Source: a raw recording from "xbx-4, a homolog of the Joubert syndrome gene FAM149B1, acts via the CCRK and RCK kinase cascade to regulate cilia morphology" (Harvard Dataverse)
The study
The authors examine XBX-4, the worm homolog of the Joubert syndrome protein FAM149B1, in sensory cilia of live C. elegans. GFP-tagged XBX-4 was filmed in AWA, amphid and phasmid cilia, in wild type and in dyf-18 mutants (DYF-18 is the CCRK kinase), for kymographs and velocity measurements. All deposited recordings are included, both those used for kymographs and those filed as not moving or discarded.

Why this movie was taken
It is one of the wild-type AWA recordings. The view is the head; AWA is an olfactory neuron. Grey is XBX-4::GFP, expressed from a gpa-4-derived promoter (promoter and tag order inferred from the file name); dendrites and tissue autofluorescence may also appear. Single plane, 512 x 512 px, 0.133 µm per pixel; 229 frames, 0.262 s apart, 0 to 59.8 s. Each frame averages three raw frames, so very fast changes are blurred. Gamma 0.5, no bleach correction; the brightest spots may clip. The stack was probably motion-aligned, so shifting black edges and whole-image jumps or rotations can be artefacts. No stimulus is recorded; age, immobilisation and orientation are unknown.

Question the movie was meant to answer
Where is XBX-4::GFP in wild-type AWA cilia, and does any of the signal change position over about a minute?

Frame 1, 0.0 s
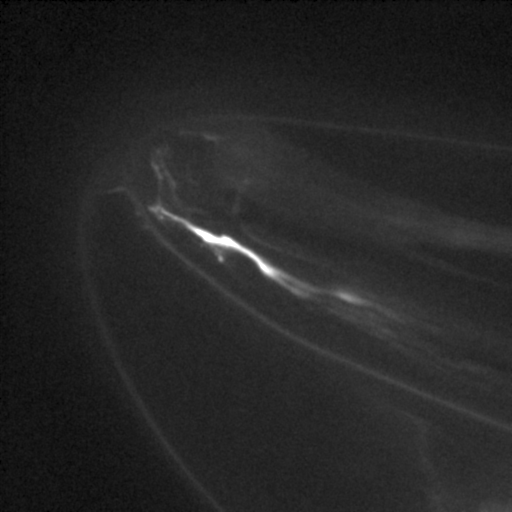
The AWA neurons detect attractive odours such as diacetyl. Each sends a dendrite to the nose, ending in a cilium that passes through a transition zone and splits into fine, microtubule-supported branches, a large membrane surface for odorant receptors. In worm cilia, kinesin-II and OSM-3 carry intraflagellar transport (IFT) trains outward and dynein returns them. XBX-4, the worm counterpart of FAM149B1, regulates the CCRK kinase DYF-18 in several sensory neurons [PMC9391949], part of a kinase cascade that sets cilium length and shape. The recording asks whether XBX-4 travels like IFT cargo, diffuses, or stays anchored; a particle moving at about 1 µm/s would shift roughly two pixels per frame.

At the start, XBX-4::GFP fills a continuous, thick process behind the nose tip, called the trunk here. It is probably the AWA ciliary stalk and its base, perhaps with the end of the dendrite. The protein also enters thinner anterior extensions and a short side twig ending in a small knob, consistent with AWA's branching. It therefore seems not to be confined to the base, though the brightest stretch may be clipped, hiding internal differences. Farther back, a separate swelling lies along faint dendrite-like strands; it could be a dendritic ending, a ciliary base or part of another neuron. One frame cannot separate moving from stationary protein.

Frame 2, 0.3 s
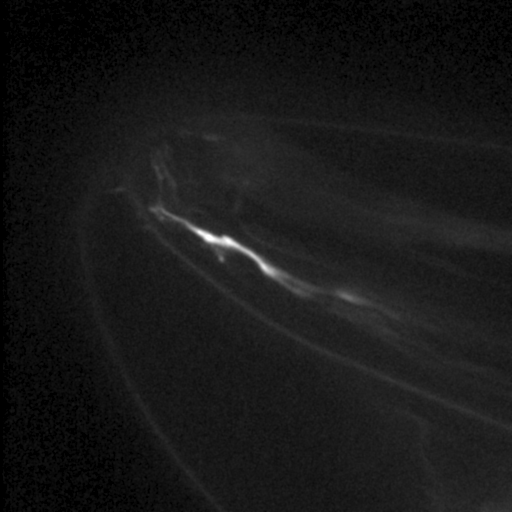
XBX-4 holds the same arrangement in the AWA cilium over this quarter second: the trunk, the knobbed side twig, the anterior branches and the swelling farther back all keep their places, and no separate particle can be followed between them. The whole head dims together, including the cuticle outline and background, so this is a change in illumination or frame processing rather than XBX-4 leaving the cilium.

With less clipping, the trunk proves uneven. XBX-4 is densest in two adjoining swellings near the side twig and again farther back, where two fainter strands meet the trunk. These enrichments could be wider membrane compartments holding more protein, sites where XBX-4 is retained, or branches overlapping in depth; without a membrane marker these cannot be told apart. One interval does not exclude transport, because a particle at IFT speed would move only about a quarter of a micrometre and could be lost within so bright a trunk.

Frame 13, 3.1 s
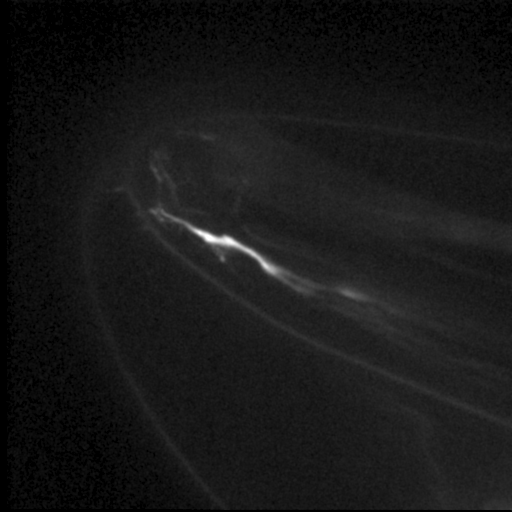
XBX-4 keeps a stable distribution in the AWA cilium for nearly three seconds. The paired swellings by the knobbed twig, the density where the two fainter strands meet the trunk, and the swelling farther back all persist. A particle travelling steadily at 1 µm/s would have gone almost 3 µm in this time, so these main enrichments are not single IFT trains passing through. They more probably mark wider membrane compartments or places where XBX-4 is held, although a steady peak can also hide molecules that enter and leave at equal rates.

The small displacement of the rear swelling is matched by a shift of the nearby cuticle, pointing to head movement or image alignment rather than transport. No separate spot can be followed along the fainter strands or anterior branches, but small trains carrying little XBX-4 could still be lost against the bright trunk. The stable pool is therefore clear, while a minor mobile fraction remains possible.

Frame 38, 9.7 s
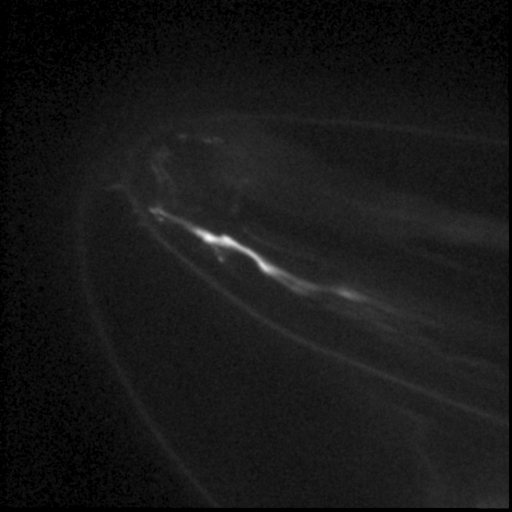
XBX-4 keeps its main pattern in the AWA cilium through nearly ten seconds: the paired swellings, the knobbed twig, the density where the fainter strands join the trunk and the rear swelling all stay in order and in place. Steady transport at 1 µm/s would have covered over 6 µm in this interval, so the case for a held or compartment-bound pool grows stronger, though balanced exchange could still maintain these peaks.

The clear change comes in the last second or so. The trunk just anterior to the paired swellings falls to less than half its brightness, the fine anterior branches blur, and a faint streak on the opposite side of the head resolves into separate spots. By 9.7 s the two posterior strands have become about a third brighter, while the rear density is no brighter than before. The whole front stretch fades at once, with no bright front running along the trunk, and the nose cuticle slips forward relative to it. A tilt of the head, lifting the front of the process out of focus and bringing the strands in, explains this better than redistribution of XBX-4. The new spots are therefore weak evidence for XBX-4 movement, and no spot can be followed progressing along a branch.

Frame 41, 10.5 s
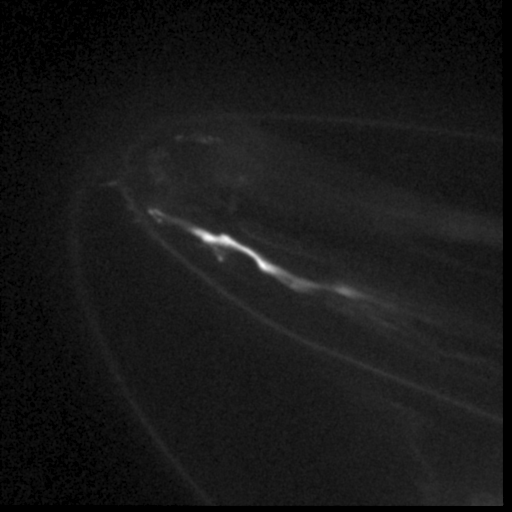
XBX-4 stays put in the AWA cilium while the head around it continues to move. The paired swellings, knobbed twig and trunk keep their order and spacing, whereas the nose cuticle slides forward relative to them by about 0.5 to 0.8 µm in 0.8 s. That is close to IFT speed, but the cuticle moves too, so it is tissue motion or tilt. The frame border shifts the same way by about 0.7 µm, so the process was probably drawn backward inside the head, with the alignment holding it still.

Focus probably explains the other changes, which now see-saw along the process. The trunk in front of the paired swellings stays at about 40% of its early brightness, and the curved branch beyond the tip fades, while the rear density brightens by nearly a third and the two strands where they meet it by about a quarter. A tilting process would do this at once, whereas carrying XBX-4 backward would need a travelling front, and none is seen. The anterior tip resolves more clearly as a small fork. The spots on the opposite side also shift slightly forward with the head, supporting the earlier caution against reading them as transport. No spot travels independently along a branch, though this tilt makes weak trains harder to exclude.

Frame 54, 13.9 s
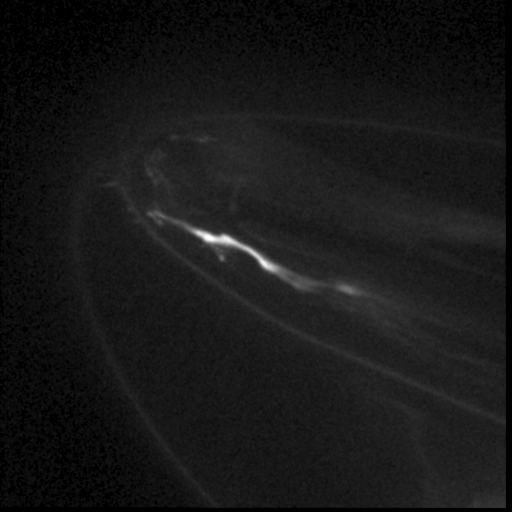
XBX-4 remains in place along the AWA trunk while finer processes near the nose come back into view. The paired swellings, the knobbed twig and the main density behind them keep their order and spacing for another 3.4 s, long enough for steady IFT at 1 µm/s to cross about half the distance between the front and rear densities. No peak makes that journey, which again favours a retained or compartment-bound pool, with balanced exchange still possible.

The tilt now starts to reverse. The rear density and posterior strands are brightest at about 12 s, with the density half again as bright as at the start, and then fade; the trunk behind the fork recovers from about 40% to nearly 70% of its early brightness, mostly in the last second. Front and rear change in opposite directions without any front crossing the trunk, so the focal plane is moving rather than XBX-4. Beyond the forked tip, a faint curved process sharpens over the same second or two, along much of its length at once. It may be a distal AWA branch, although its connection to the trunk is not resolved here. Its reappearance supports the earlier view that fading here reflected focus rather than loss of protein.

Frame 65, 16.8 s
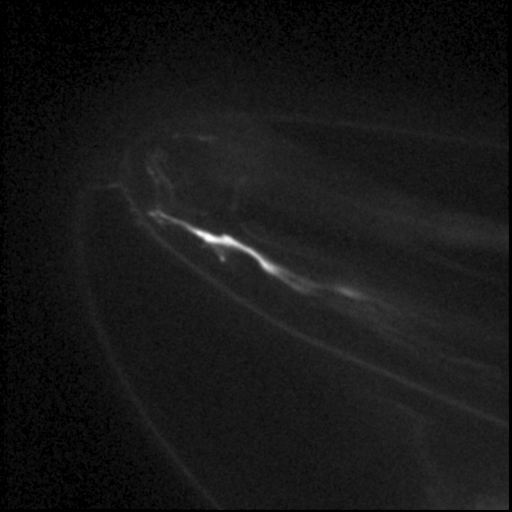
XBX-4 keeps its established pattern along the AWA trunk for another 2.9 s, while small changes in head position alter the view of the thinner processes. The paired swellings, knobbed twig and main density behind them do not migrate, extending the evidence for a retained or compartment-bound pool, still possibly sustained by balanced exchange.

The rear swelling gradually becomes softer and more elongated, tapering into a faint posterior strand. This continuity makes a dendritic ending or ciliary base somewhat more plausible, though the strand cannot be assigned to AWA with confidence. Its backward displacement is only about 0.3 µm, and nearby tissue shifts too, so motion or tilt explains it better than transport. Near the nose, the curved process resolves into two roughly parallel faint lines, probably separate distal branches or opposite edges of one membrane sheet. They sharpen together without an advancing front, so refocusing is likelier than new delivery of XBX-4; weak trains remain unexcluded.

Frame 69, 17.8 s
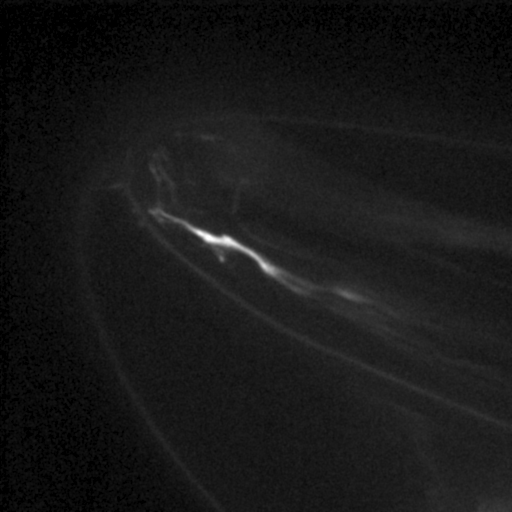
XBX-4 stays in its established places along the AWA trunk for another second. The paired swellings, the twig and the density behind them keep their spacing, and no peak covers the roughly 1 µm expected of steady IFT. The rear swelling also keeps its position relative to the trunk, so its earlier backward displacement did not continue as a steady run.

The finer anatomy is clearer. Near the nose, one of the two parallel lines reaches the forked tip again, as it did in the first eight seconds. A junction that returns at the same place makes it more likely that these are distal AWA branches, although overlap in depth could mimic one. AWA branches are known to spread dorsally and ventrally into the neighbouring lips, wrapped by sheath glia [PMC3965213], which fits lines that leave the fork at a steep angle. Behind the trunk, the two strands separate more cleanly, and a thin bridge, faintly visible since the start, seems to link one of them to the rear swelling. A narrow neck before a wider compartment would fit a transition zone and ciliary base, but that is a guess without a marker. These details sharpen gradually without an advancing front, so a small focus change explains them better than XBX-4 delivery.

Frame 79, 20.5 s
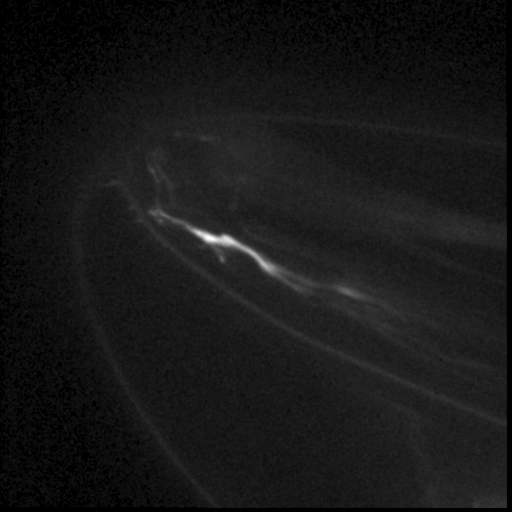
XBX-4 keeps its fixed pattern in the AWA cilium for another 2.7 s. The paired swellings, knobbed twig, main density behind them and rear swelling hold their order and spacing, while steady IFT at 1 µm/s would have covered nearly 3 µm. A retained or compartment-bound pool, perhaps with balanced exchange, still fits best.

The cilium and the cuticle do move relative to each other. Mostly in the last second, the nose outline and the spots on the opposite side slip forward by roughly half a micrometre past the trunk. Because the alignment follows the trunk, the cilium itself may have been drawn slightly backward inside a nearly still cuticle, perhaps by pharyngeal or head muscle activity. The rear swelling stays with the trunk, so both probably belong to the same mechanically linked sensory bundle, though this does not prove they are one neuron.

One of the parallel lines near the nose still appears to meet the forked tip, modestly supporting a distal AWA branch. No independent XBX-4 spot travels along it.

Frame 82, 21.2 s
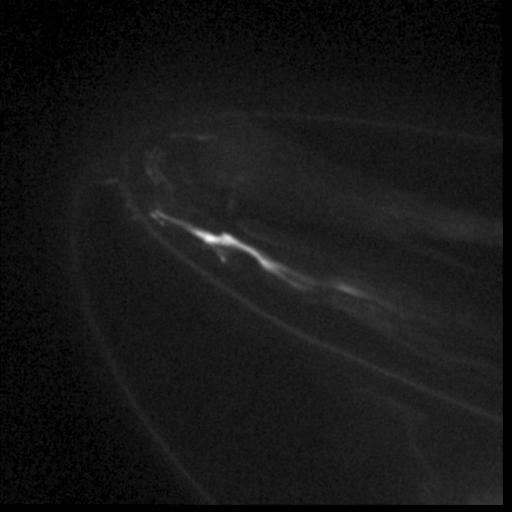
XBX-4 stays in place along the AWA trunk while the surrounding head tissue continues to slip forward. The paired swellings, knobbed twig, rear density and separate posterior swelling keep nearly the same spacing. The nose cuticle and the spots on the opposite side advance roughly another half micrometre past the trunk. Again, this is near IFT speed, but shared movement of cuticle and spots points to tissue motion, probably muscle-driven, with the trunk held still by alignment.

The fine processes near the nose bend and blur, and the line that met the forked tip no longer reaches it clearly, while the fork's two prongs remain visible. The trunk just behind the fork dims by about a fifth at the same time, so the link most likely tilted out of focus. Overlap in depth is still possible, but the same line met the fork in the first eight seconds, was lost when the front of the trunk dimmed at 9.7 s, and returned with it by 17.8 s; this pattern fits a real distal branch better than a chance crossing. No separate XBX-4 spot leaves the fork or crosses the gap, so the change gives no evidence of transport.

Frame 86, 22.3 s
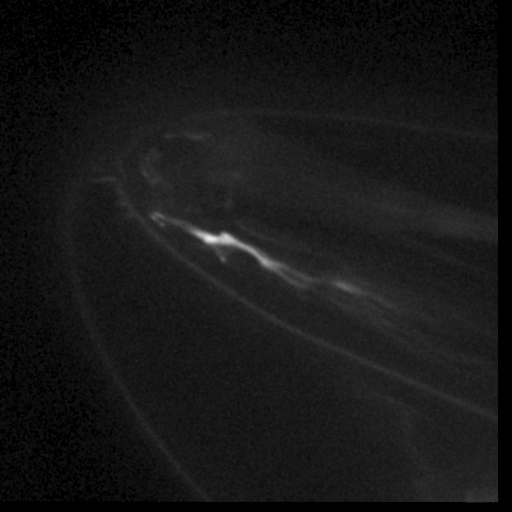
The AWA trunk keeps its XBX-4 pattern while the nose tissue slips about another 0.6 µm forward past it over 1.1 s. The frame border shifts by a similar amount, so the cuticle was probably nearly still and the process was drawn backward inside it, with the alignment cancelling that motion. The paired swellings, knobbed twig and main rear density do not rearrange, so XBX-4 shows no transport along the trunk. The forked tip keeps its distance along the trunk but swings sideways by about a quarter of a micrometre, together with the cuticle beside it, as if the ending were held laterally by its surroundings yet free to slide lengthwise.

The rear swelling ends closer to the trunk by 0.3 to 0.4 µm, moving less than the cuticle. A slight buckling or tilt of the sensory bundle would explain this, and it weakens the earlier argument that the swelling moves rigidly with the trunk. The front and rear of the trunk also dim by about a fifth, most simply through defocus. The curved process near the nose travels with the nose tissue, and its lower end fades, widening the gap to the fork. It may belong to another structure, or be a distal AWA branch held by surrounding tissue; no XBX-4 spot crosses the gap.

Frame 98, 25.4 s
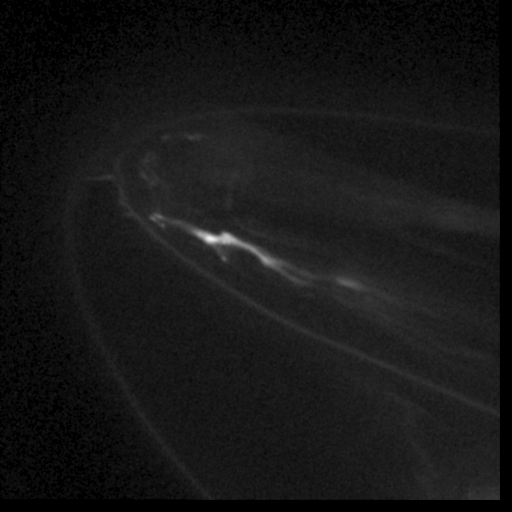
XBX-4 keeps its established pattern along the AWA trunk for another 3.1 s, while the forward slip of the nose tissue comes to rest. The paired swellings, knobbed twig and rear density stay in order, although steady IFT at 1 µm/s would have covered about 3 µm. That the tissue moved and then settled without rearranging these peaks favours a retained or compartment-bound pool, with balanced exchange still possible.

The process is now much dimmer than at 17.8 s: the paired swellings keep about 70% of that brightness, the rear density about half and the stretch behind the fork about 40%. Most of this fell during the sliding, and it differs along the process, so defocus is the main suspect, with bleaching adding to it; loss of XBX-4 is not shown. The rear swelling softens and loses about a quarter of its signal in the last second.

The remaining motion looks like a turn of roughly one degree: the rear swelling and nearby cuticle shift sideways the same way by nearly half a micrometre, while the front of the head shifts the opposite way. This could be a small head movement or an alignment correction, but not transport. The swelling keeps its spacing along the trunk, so its earlier approach does not continue. The curved process looks patchier and the opposite streak breaks into spots, without a trackable spot along either.

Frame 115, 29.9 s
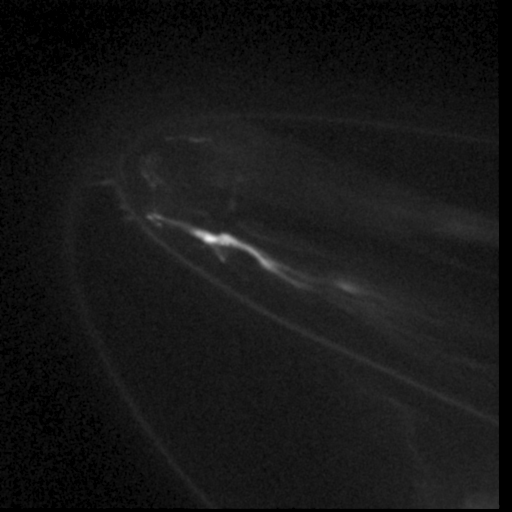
XBX-4 stays in place along the AWA trunk for another 4.5 s, in which steady IFT at 1 µm/s would have crossed about a third of the 12 µm bright stretch, or more than half the way from the paired swellings to the rear density. The paired swellings, side twig and rear density do not migrate, so a retained or compartment-bound pool remains the best reading, with balanced exchange still possible.

The head's turn peaks at about 26 to 27 s and then reverses. From then the posterior cuticle shifts back sideways by 0.5 to 0.9 µm, the rear swelling follows by about half a micrometre, and the streak on the opposite side slides backward by about 0.4 µm. This joint motion suggests a small head movement or alignment correction rather than transport.

At the turning point the rear swelling briefly drops to about half its earlier brightness and then recovers within two or three seconds, while the trunk dips less. So quick a loss and return, timed with the turn, fits the swelling leaving the focal plane better than XBX-4 leaving the swelling. Focus probably also explains the less distinct twig knob and the thinner opposite streak. No spot travels along any of these processes, but weak trains within the trunk could still be hidden.

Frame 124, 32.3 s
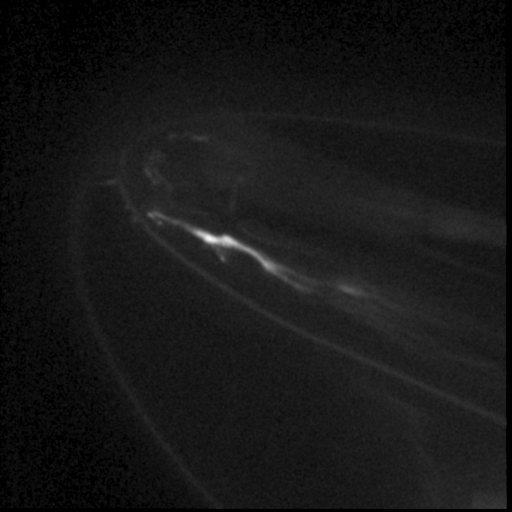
XBX-4 keeps its pattern in the AWA trunk for another 2.4 s, with the paired swellings, side twig and rear density in their usual order. The process now seems to ease forward inside the head, reversing part of its earlier withdrawal. Relative to the aligned trunk, the nose tissue slides backward by roughly 0.3 to 0.4 µm, and the frame border shifts the same way by about 1 µm, much of it in the last 0.8 s. Relaxing muscle or elastic recoil could cause this, though neither is seen directly. The forked tip swings back sideways by about a third of a micrometre, again together with the cuticle beside it.

The rear swelling also moves slightly away from the trunk, by about 0.2 to 0.3 µm. That fits stretching or tilting of the sensory bundle and undoes part of its earlier approach, so the swelling is probably only flexibly linked to the trunk. The curved process near the nose sharpens and a faint extension reappears toward the fork, still without a resolved connection, while the trunk behind the fork brightens a little. No XBX-4 spot advances along it, so refocusing remains likelier than delivery.

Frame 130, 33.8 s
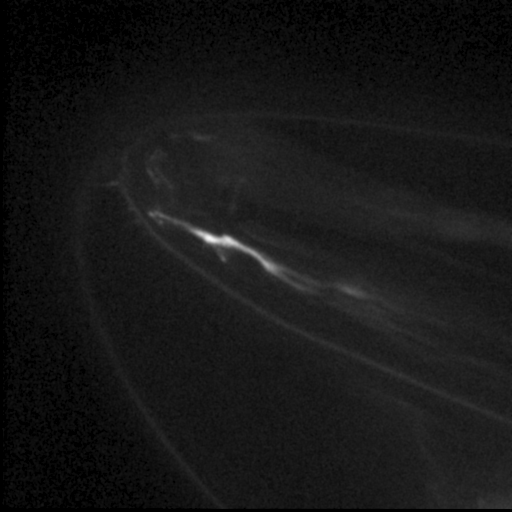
XBX-4 keeps its trunk pattern for another 1.5 s: the paired swellings, twig and rear density hold their spacing, though steady IFT at 1 µm/s would have carried a peak about 1.5 µm. The retained or compartment-bound reading stands.

The process continues easing forward. The aligned frame border drifts backward by roughly 1 µm, gradually and with small jitters, while the nose tip slips back only about 0.3 µm relative to the trunk. The nose and the process are therefore probably now advancing largely together, unlike the earlier sliding inside the cuticle. The opposite streak and rear swelling each lag by about 0.2 µm, as flexible tissue or a slight tilt would allow.

The rear swelling is now back at about the distance from the trunk that it held before the withdrawal, so its approach was elastic rather than a lasting change of position. The thin bridge between it and one trunk strand is still visible. This modestly supports a physical link, perhaps a narrow neck before a ciliary base, although overlap in depth is possible. No XBX-4 spot crosses it.

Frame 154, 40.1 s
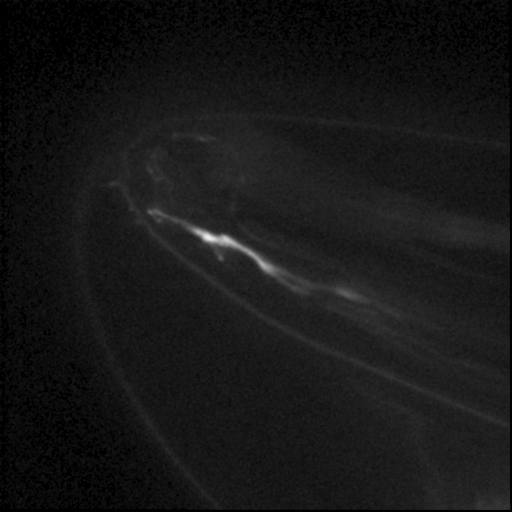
XBX-4 keeps its established pattern along the AWA trunk for another 6.3 s. The paired swellings, twig and rear density stay in order, although steady transport at 1 µm/s could have carried a peak about the full distance from the paired swellings to the rear density. A retained or compartment-bound pool, perhaps with balanced exchange, still fits best. The nose tissue, the curved process and the opposite streak drift smoothly backward together relative to the trunk, by about 0.3 to 0.5 µm, while the frame border hardly moves; the head is settling slowly around a nearly still process.

The bridge from the upper strand to the rear swelling is now nearly continuous, and the swelling tapers into a longer posterior strand. This strengthens a physical link, although overlap remains possible. However, the swelling lies roughly 28 µm behind the forked tip, whereas amphid channel cilia are typically under 10 µm, so a ciliary base looks less secure here and a dendritic swelling deserves equal weight. Near 39 s the trunk behind the fork and the curved nose process fade while the opposite streak becomes more continuous, probably through a slight tilt; no XBX-4 spot travels along either.

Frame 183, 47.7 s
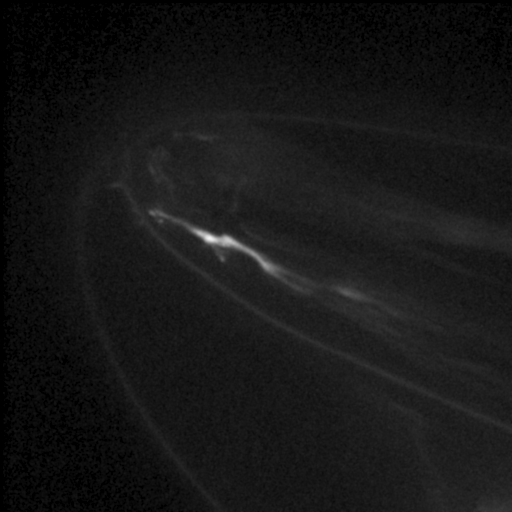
XBX-4 holds the same pattern in the AWA trunk for another 7.6 s, long enough for steady transport at 1 µm/s to carry a peak from the paired swellings to the rear density. Neither peak migrates, and the twig stays in place. A steady pattern does not mean steady molecules, though: a small protein diffusing freely could cross this distance in seconds and would still look brightest wherever the process is widest. Photobleaching and recovery would be needed to tell binding from diffusion in an uneven compartment.

Between about 42 and 46 s the nose tissue slips back by nearly half a micrometre relative to the trunk and then returns. During this excursion the trunk behind the fork brightens slightly and one of the paired lines again visibly meets the forked tip, near 44 s, before fading by 47.7 s. This is at least the third time the line has joined the fork at the same place when the tip came into focus, which strengthens the case for a distal AWA branch. The bridge to the rear swelling softens over the same interval, so the physical link there remains tentative. Slight tilt explains these changes better than delivery, as no XBX-4 spot can be followed.

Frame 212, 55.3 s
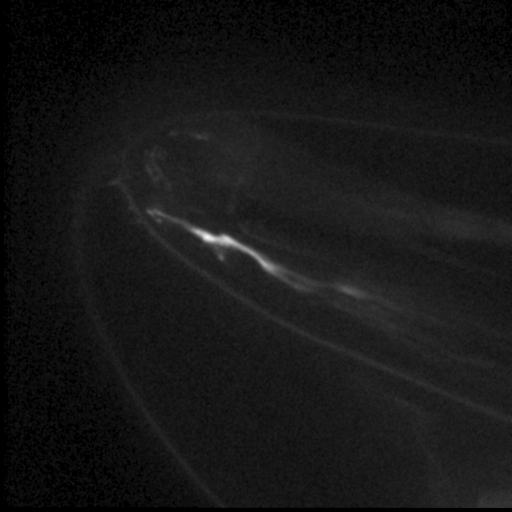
XBX-4 keeps its pattern along the AWA trunk for another 7.6 s. The paired swellings, side twig and rear density stay put, although steady transport at 1 µm/s could have carried a peak from the paired swellings to the rear density. Retention, or free diffusion within an uneven compartment, still fits, and the images cannot separate the two.

The head turns by roughly one degree around the process, opposite to the turn noted at 29.9 s. The posterior cuticle shifts sideways by about 1 µm, the rear swelling by about 0.4 µm in the same direction, and the streak on the opposite side slides forward by about a third of a micrometre. The frame edge stays nearly level, so a small real head movement seems likelier than an alignment rotation, and XBX-4 need not move to explain it.

The rear swelling looks more compact, its bridge to the upper strand is a little clearer again, and the twig's knob is more distinct. The swelling keeps its distance along the trunk and no spot crosses the bridge, so refocusing is the likelier cause, and the physical link remains tentative.

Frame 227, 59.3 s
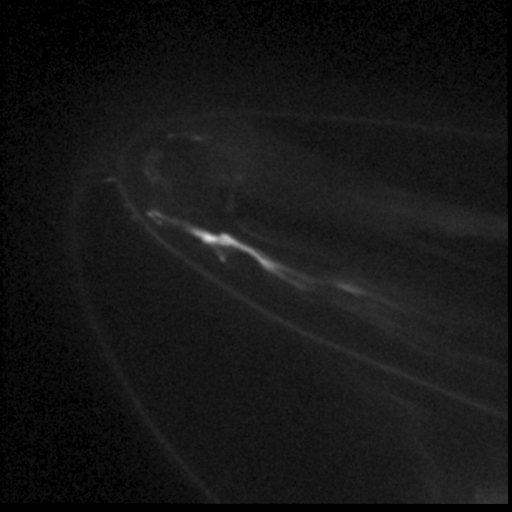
XBX-4 ends the minute in AWA with its peaks in the same places, though dimmer than at the start. The paired swellings, side twig and rear density hold their positions for another 4 s, in which steady transport at 1 µm/s would have carried a peak about half the distance between them or more. Across the whole recording no spot or train of XBX-4 progresses along the process; a steady train carrying about a twentieth of the local brightness should have shown in the trunk, though one twice as strong might be needed in the faint front stretch. Most of the visible protein is therefore retained or diffusing within an uneven compartment, while weaker trains remain possible.

Compared with the first seconds, the paired swellings keep about 60% of their brightness and the rear density a little under half. Bleaching and defocus together explain this most simply. The process again seems to be drawn backward within the head. The nose cuticle slips forward past the aligned trunk by about 0.6 µm, and the frame border shifts the same way by about twice as much, largely in the last second or so. The opposite streak follows only partly, while the trunk just behind the fork dims by about a third, much as at 9.7 s. Movement and tilt of living tissue explain this better than XBX-4 leaving.

